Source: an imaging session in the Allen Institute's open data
# Inhibitory neurons in visual cortex quieten when a running mouse stops to drink

A mouse runs on a disc, watching a picture flash on and off. The picture changes. The mouse brakes, licks up a drop of water and runs on. For about one second of that routine, nearly the whole inhibitory population in the upper layers of its primary visual cortex loses activity. Of 420 inhibitory neurons recorded together in this session, 401 fell and five rose. The next flash arrived on schedule and left almost no mark on them.

The same cells held two other surprises. Two fifths of them favoured the same one of eight pictures, and those cells surged when the pictures ended altogether. Their calcium also kept a readable record of each picture for seconds after it had been replaced. That record looks like memory, but the pause for drinking suggests a simpler explanation.

## The circuit and the experiment

Cortical inhibitory neurons fall into a few families. Parvalbumin cells pool the activity of nearby excitatory neurons and inhibit their cell bodies. Somatostatin cells inhibit dendrites. Cells containing vasoactive intestinal peptide (VIP) mainly inhibit other inhibitory cells. Layer 1, at the surface, has its own types, including slow-acting neurogliaform cells, which sit among fibres arriving from distant parts of the brain.

In this 16-week-old female mouse, the calcium indicator jGCaMP8s was targeted to all inhibitory neurons, so the families are mixed and any identity suggested below is a guess. A two-photon microscope sampled eight planes about 9.5 times a second for an hour. Each plane was 400 µm wide, at depths from 36 to 304 µm. The top two lay nominally in layer 1 and the rest in layers 2/3. The 420 cells exclude apparent duplicates and cells near the edges of the drifting field of view. Response sizes are percentages of each cell's average fluorescence over the surrounding minutes.

The mouse was at the training stage in which natural pictures replace gratings. One of eight pictures, named here by catalogue number, appeared for 250 ms every 750 ms, with grey in between. Licking promptly after a change of picture, a hit, earned 10 µl of water. Thirteen changes that came with a free drop count as neither hits nor misses. For the first 33 minutes the mouse caught 68% of changes and licked at about 9% of unchanged flashes. After that it caught only 11%. Its median reaction time was 0.48 s. It ran for 80% of the hour, typically at 42 cm/s, so standing still was the exception. No record of the pupil or eye position was available.

## Inhibitory activity drops during the drink

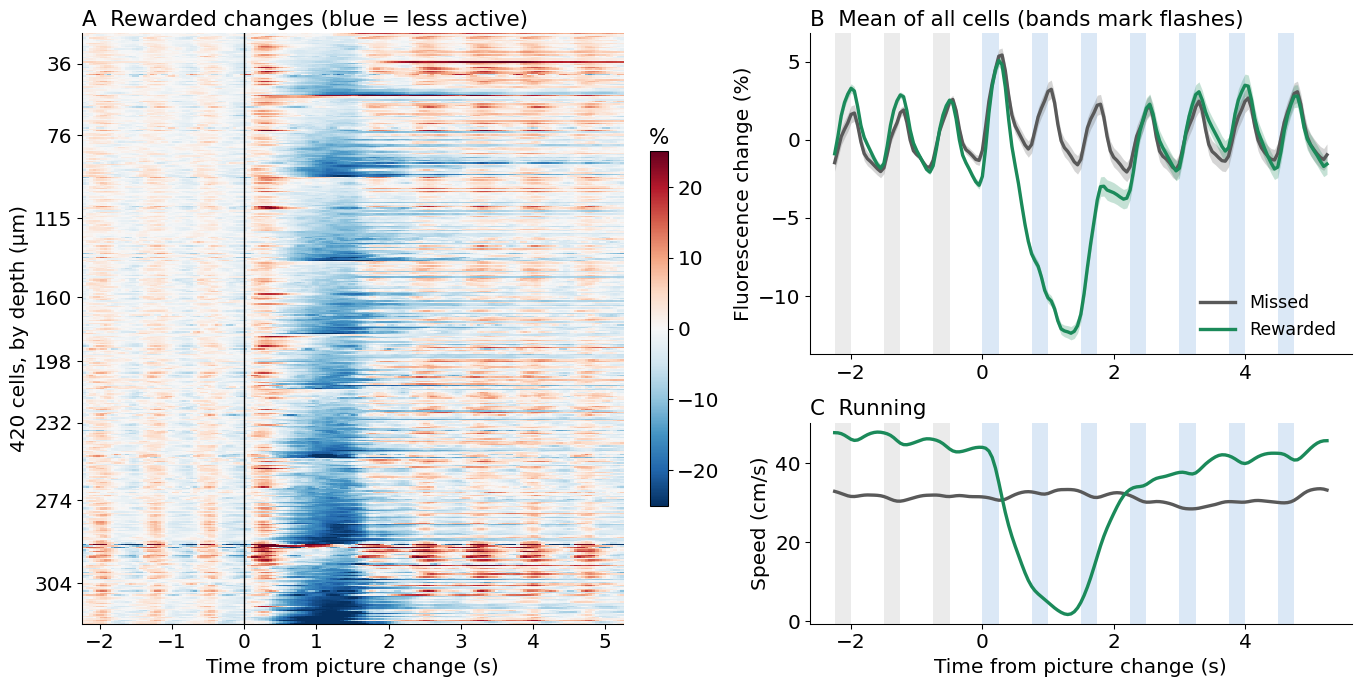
While the mouse ran, most cells followed the flashes. The population began to rise within about 75 ms of each onset and peaked at 0.3 s. In all, 356 cells were driven and 31 were suppressed. The counts became 265 and 69 after subtracting all the glow of the neuropil, the mesh of inhibitory axons and dendrites between the cells.

A rewarded change broke this rhythm. The cells first answered the new picture. Then, as the mouse slowed from 43 cm/s almost to a standstill, their fluorescence fell. Between 0.75 and 1.5 s after the change it averaged 10.5% below its earlier level, a fall about three times the size of an ordinary flash response. The trough came at 1.35 s, and the flash rhythm was back by about 2.5 s. The population fell on 109 of 110 hits. Missed changes produced no fall on average.

Movement of the brain during licking is an unlikely cause. A shift in focus should brighten some cells and dim others, yet almost all dimmed, whichever way their brightness had drifted over the hour. The neuropil dimmed too. But the cell bodies were not simply borrowing its signal: with the surrounding glow subtracted in full, they still fell by 7%.

Much of the drop belongs to stopping. When the mouse halted for one to two seconds without licking, the population fell by 6%, against 11% for rewarded halts of similar length. Largely the same cells fell furthest in both cases (rank correlation 0.71). Halts with unrewarded licks gave only about 3%. The extra fall with reward is less secure, because rewarded halts came mostly early in the hour and lick-free ones mostly late. It did persist in the later part of the session, where both kinds occurred, at 10% against 6%.

The result is unexpected because reward is known to recruit most VIP cells across the cortex, albeit slowly in visual cortex (Szadai et al., 2022), and this population should contain many. There is a precedent in the other direction: parvalbumin cells in whisker cortex fire less on successful detection trials than on misses (Sachidhanandam et al., 2016). Some cells here did rebound. Between 3 and 4.5 s after the change, 104 stood above their earlier level and 76 remained below it. The rise was largest in the topmost plane, at 4%. But that plane rose just as much after halts with no lick or water, so the rebound need not signal reward.

The probable mechanism is that stopping withdraws a shared excitatory drive, which outweighs any prompt reward signal. Narrowing of the eyelids during drinking could add to it. Less inhibitory activity need not mean that excitatory neurons are released, since they may be quietening at the same moment.

## Running triples the response to a flash

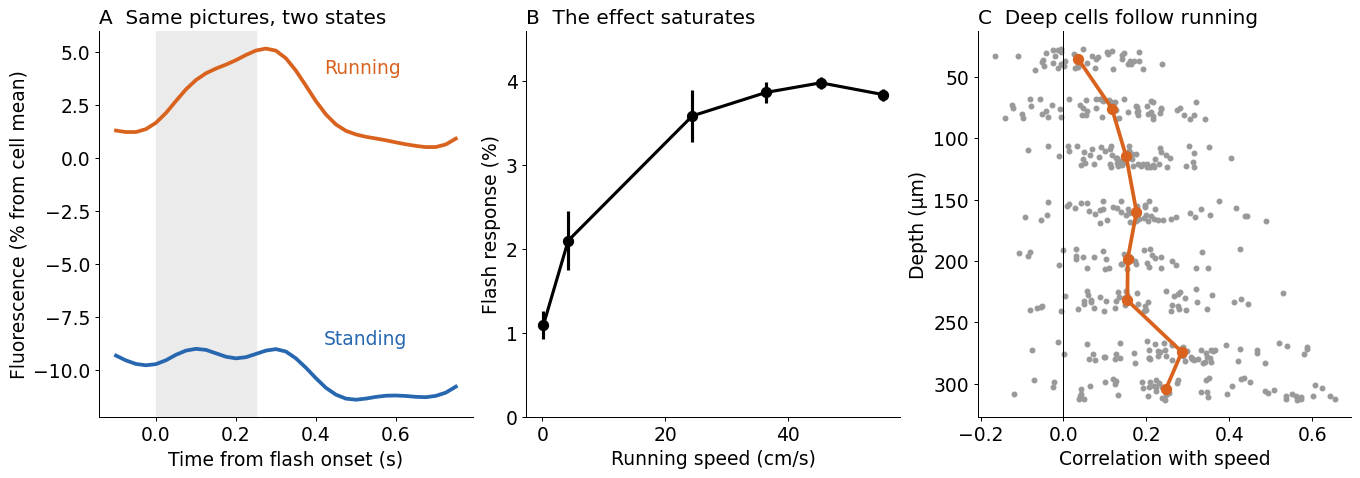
The cells depended on running well away from any lick or reward. When the mouse stood still, a flash raised the population by 1.1%. The same pictures, shown within minutes while it ran, raised it by 3.4%. The standing response was thus a third of the running one (95% interval 0.23 to 0.44, from 87 standing episodes). The sustained level of fluorescence was also 13% lower, with 385 cells significantly less active and three more active.

Once the mouse was running, speed mattered little. The flash response was 3.6% at 10 to 30 cm/s, and between 3.8 and 4.0% at every faster speed. The intermediate 2.1% at 2 to 10 cm/s comes from starts and stops, since this mouse almost never walked steadily. The response shrank within about a second of stopping. Fatigue cannot account for this, because running responses late in the hour were only about 15% smaller than early ones.

Standing did not cut off vision. The pattern that distinguished one picture from another kept about 60% of its strength, and still identified the picture on 86% of flashes. Nor was running sufficient. In the 20 s before the task, the mouse ran at 50 cm/s in front of a blank screen, and the population sat 8% below its usual level.

Running is known to increase the activity of parvalbumin, somatostatin and VIP cells alike during visual stimulation (Pakan et al., 2016). This session shows how quickly and how widely that gain is lost in a habitual runner. The likely cause is that locomotion amplifies visual drive in the thalamus and in local excitatory neurons, helped by acetylcholine, and that inhibitory cells inherit the amplification. Running and the arousal that accompanies it cannot be separated here.

## Deep cells follow movement, and upper cells change slowly

The 270 µm between the top and bottom planes held a clear gradient. In the two deepest planes, 43% of cells had a correlation with running speed above 0.3. In the two layer 1 planes, only 4% did. The drop during drinking deepened steadily from 7% at the top to 15% at the bottom. The flash response during running doubled, from 2.6% to 5.1%. Much of the layer 1 response may belong to the neuropil, since full subtraction left 0.6% there against 3.7% in the deepest planes.

The upper cells were also slower. Among cells with a clear signal, a fluctuation typically lasted about 5 s in layer 1 and the upper part of layers 2/3, but only 1.8 s in the deepest planes. Upper cells were not indifferent to movement. When the mouse stood, their sustained level fell by 6%, against 16% in deep cells. Slow swings with other causes made up more of their activity.

The gradient probably reflects a changing mixture of cell types. Parvalbumin cells, which track the local network closely, become more common with depth, while neurogliaform and VIP cells are concentrated higher up. The molecular subtype of an inhibitory cell is known to predict how behavioural state affects it (Bugeon et al., 2022). Differences in how these types handle calcium could also contribute to the difference in timescale.

## Preferences are broad, stable and lopsided

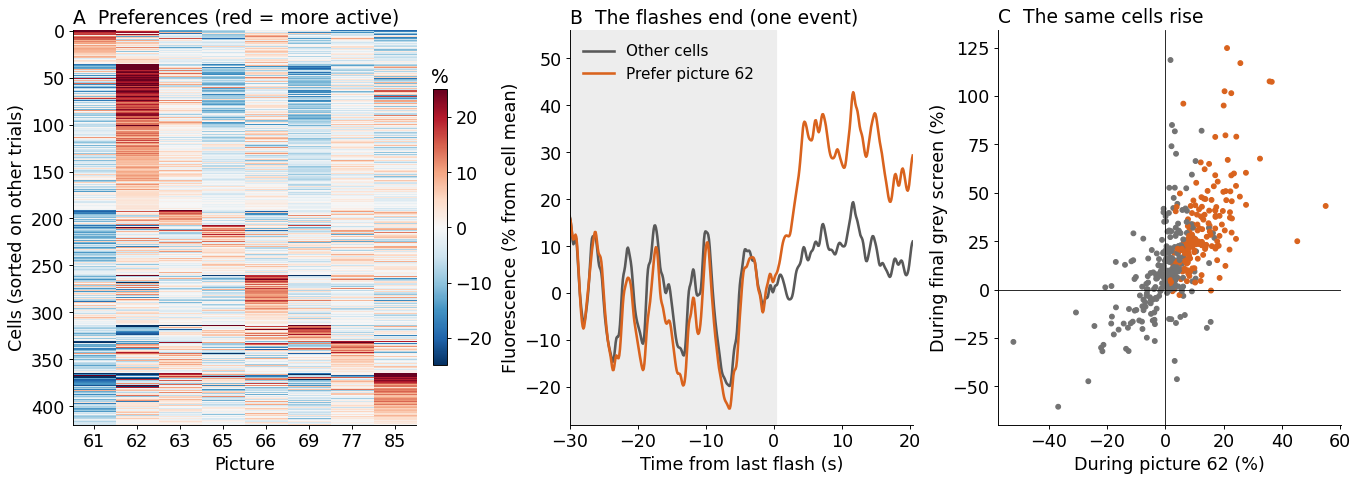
These cells did not behave like sparse feature detectors. Their fluorescence swung up and down around a sustained level, with few large, isolated events. Skewness, which is high for a trace made of rare bursts, had a median of only 0.36 and exceeded 2 in eight cells. On a scale from 0 for equal responses to all pictures to 1 for a response to only one, the median cell's inferred firing scored 0.23. Ninety percent of cell pairs were positively correlated.

Yet 415 of the 420 cells distinguished among the pictures better than chance. For the median cell, the best and worst pictures differed by 19% in sustained fluorescence. These preferences held through the hour, despite the mouse's loss of interest. A cell's profile across the eight pictures in the first half hour matched that in the second with a median correlation of 0.86, close to the 0.92 between interleaved sets of trials. The favourite stayed the same in 63% of cells, against 22% expected by chance.

The favourites were far from evenly shared. Picture 62 gave the highest sustained level in 178 cells, or 42%, while the runner-up won 57. In layer 1 its share reached 53%. The bias appeared in both halves of the session and at matched running speeds, and survived full subtraction of the neuropil. Picture 62 did not evoke large responses to individual flashes, where pictures 63 and 77 led. It raised the level on which they rode.

Inhibitory neurons are generally thought to be broadly tuned because they pool many excitatory neighbours. Cells under one small window also view much the same part of the screen, so a shared favourite may reflect what one picture contains at that spot.

## The cells that favour one picture surge when the pictures end

After the last flash the screen was presumably grey for 20 s, and inhibitory activity climbed. From 4 to 19 s it averaged 19% above its usual level. No equally long stretch of the task had exceeded 12%. The mouse was averaging only 9 cm/s, which should have lowered activity.

Cells that preferred picture 62 rose by 32% and the others by 10%. Across cells, the response to that picture predicted the surge with a rank correlation of 0.68, and no other picture gave a correlation above 0.05. But these cells also swung together while other pictures stayed unchanged, and a cell's part in those swings predicted its surge at least as well, at 0.75. Grey alone was not enough. Before the task, the blank screen left the cells that preferred picture 62 about 2% below their usual level, although the others sat 13% below.

VIP cells are known to ramp up when an expected flash is omitted in this task (Garrett et al., 2020), and to favour low contrast (Millman et al., 2020). One guess is that picture 62 offers little contrast to this patch of cortex. It and the empty screen would then both release cells that stronger pictures hold down. A rival is that both raise arousal. That would fit the shared swings, and the engaged mouse licked in error at 14% of repeats of picture 62, against 7% for other pictures. The ending happened only once, and neither the pictures nor the pupil could be examined, so the question stays open.

## The old picture lingers, probably as leftover calcium

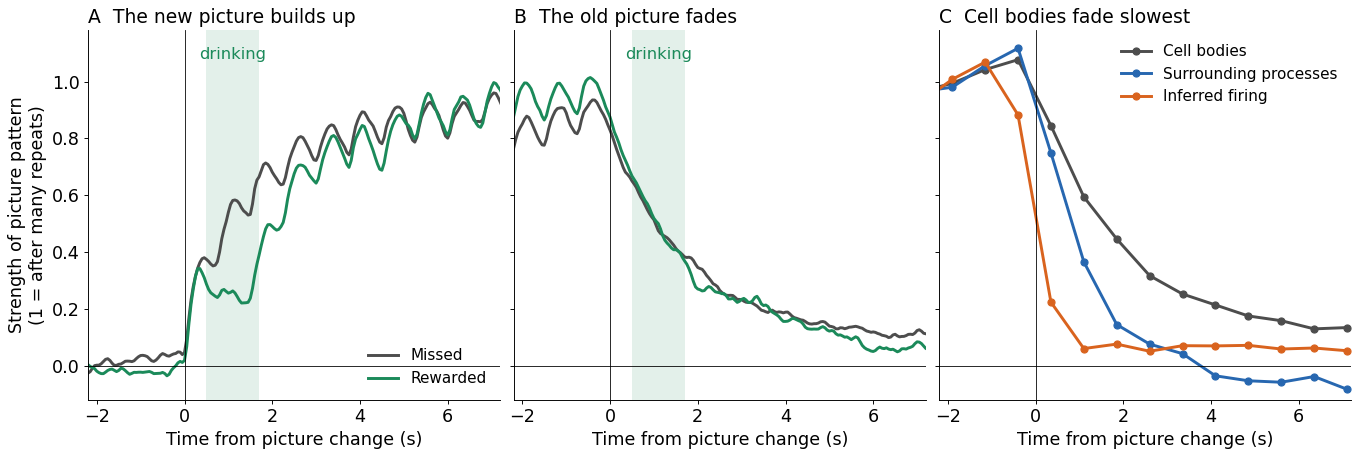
Each picture set up its own pattern across the population, and the pattern outlasted the flash. During steady running, once a picture had repeated several times, a single snapshot near the end of the grey gap identified it on 99.7% of held-out flashes, where chance is 12.5%.

The pattern was slow to turn over. After a missed change, the new pattern reached 29%, 52%, 66% and 75% of its full strength over the first four flashes. The old one took about 1.3 s to halve. Half a second after a change, when the mouse would normally be licking, the cell bodies still resembled the old picture more than the new. The previous picture could be identified 80% of the time at the fifth flash of its successor, and 43% of the time at the tenth, about 7 s on. Chance was 14%.

A task that requires comparing each picture with the last invites reading this as memory held in persistent firing. Three observations argue against it.

First, the drink affected the two patterns differently. The new pattern stalled at 24% through the second flash, as expected if visual drive had been turned down. It also grew little on missed changes when the mouse happened to stop. The old pattern kept fading at almost its usual pace, halving in 1.2 s. A trace maintained by firing should have suffered when nearly every cell lost activity, whereas a passive residue would not.

Second, the surrounding axons and dendrites forgot faster. By the third flash they retained 14% of the old pattern, while cell bodies retained 45%. Thin processes are expected to clear calcium faster than cell bodies do.

Third, firing inferred from the rises in fluorescence switched to the new picture on the first flash, and kept only about 6% of the old pattern by the second. This is the weakest of the three arguments, because such inference assumes that slow decay is passive.

The likeliest account is that these cell bodies, with the indicator inside them, add up calcium over several flashes while their firing follows the present picture. A small persistent component of firing is not excluded.

## The cells signal changes that the mouse ignores

The population did register a change promptly. During running, the first flash of a new picture raised fluorescence by 6.1%, against 3.5% for later repeats of the same picture. The enhancement was significant in 243 cells and reversed in 20. It was proportionally greatest in layer 1, where repeats evoked little, at 2.3-fold against 1.5-fold in the deepest planes. It was gone by the second flash.

Its size was only a weak guide to the decision. In the first 33 minutes, leaving aside the often-missed picture 77, the extra response was 3.1 percentage points on hits and 2.0 on misses. Running speed and time in the session could account for about half of that gap. Misses after the mouse had lost interest still carried 1.8 points. The detailed pattern across cells also separated changes from repeats slightly better on hits than on early misses, scoring 0.96 against 0.91 where 0.5 is chance.

Picture 77 made the gap between cortex and behaviour plain. During the engaged period the mouse caught only 4 of 18 changes to it, against 91 of 121 changes to other pictures. Yet those changes drove the inhibitory population by 8.6%, compared with 6.7% for the rest. The picture was a strong stimulus even when repeated, but a change still added 3.9 points, against 2.9 for the others.

The enhancement fits the proposal that input synapses weaken with repetition, so that a new picture arrives through fresh ones (Hu et al., 2021). Such a mechanism would report a change whether or not the animal acted. For picture 77, this patch of cortex had the evidence. A reasonable guess, in a mouse still in training, is that the circuits downstream had not yet learned to use it.

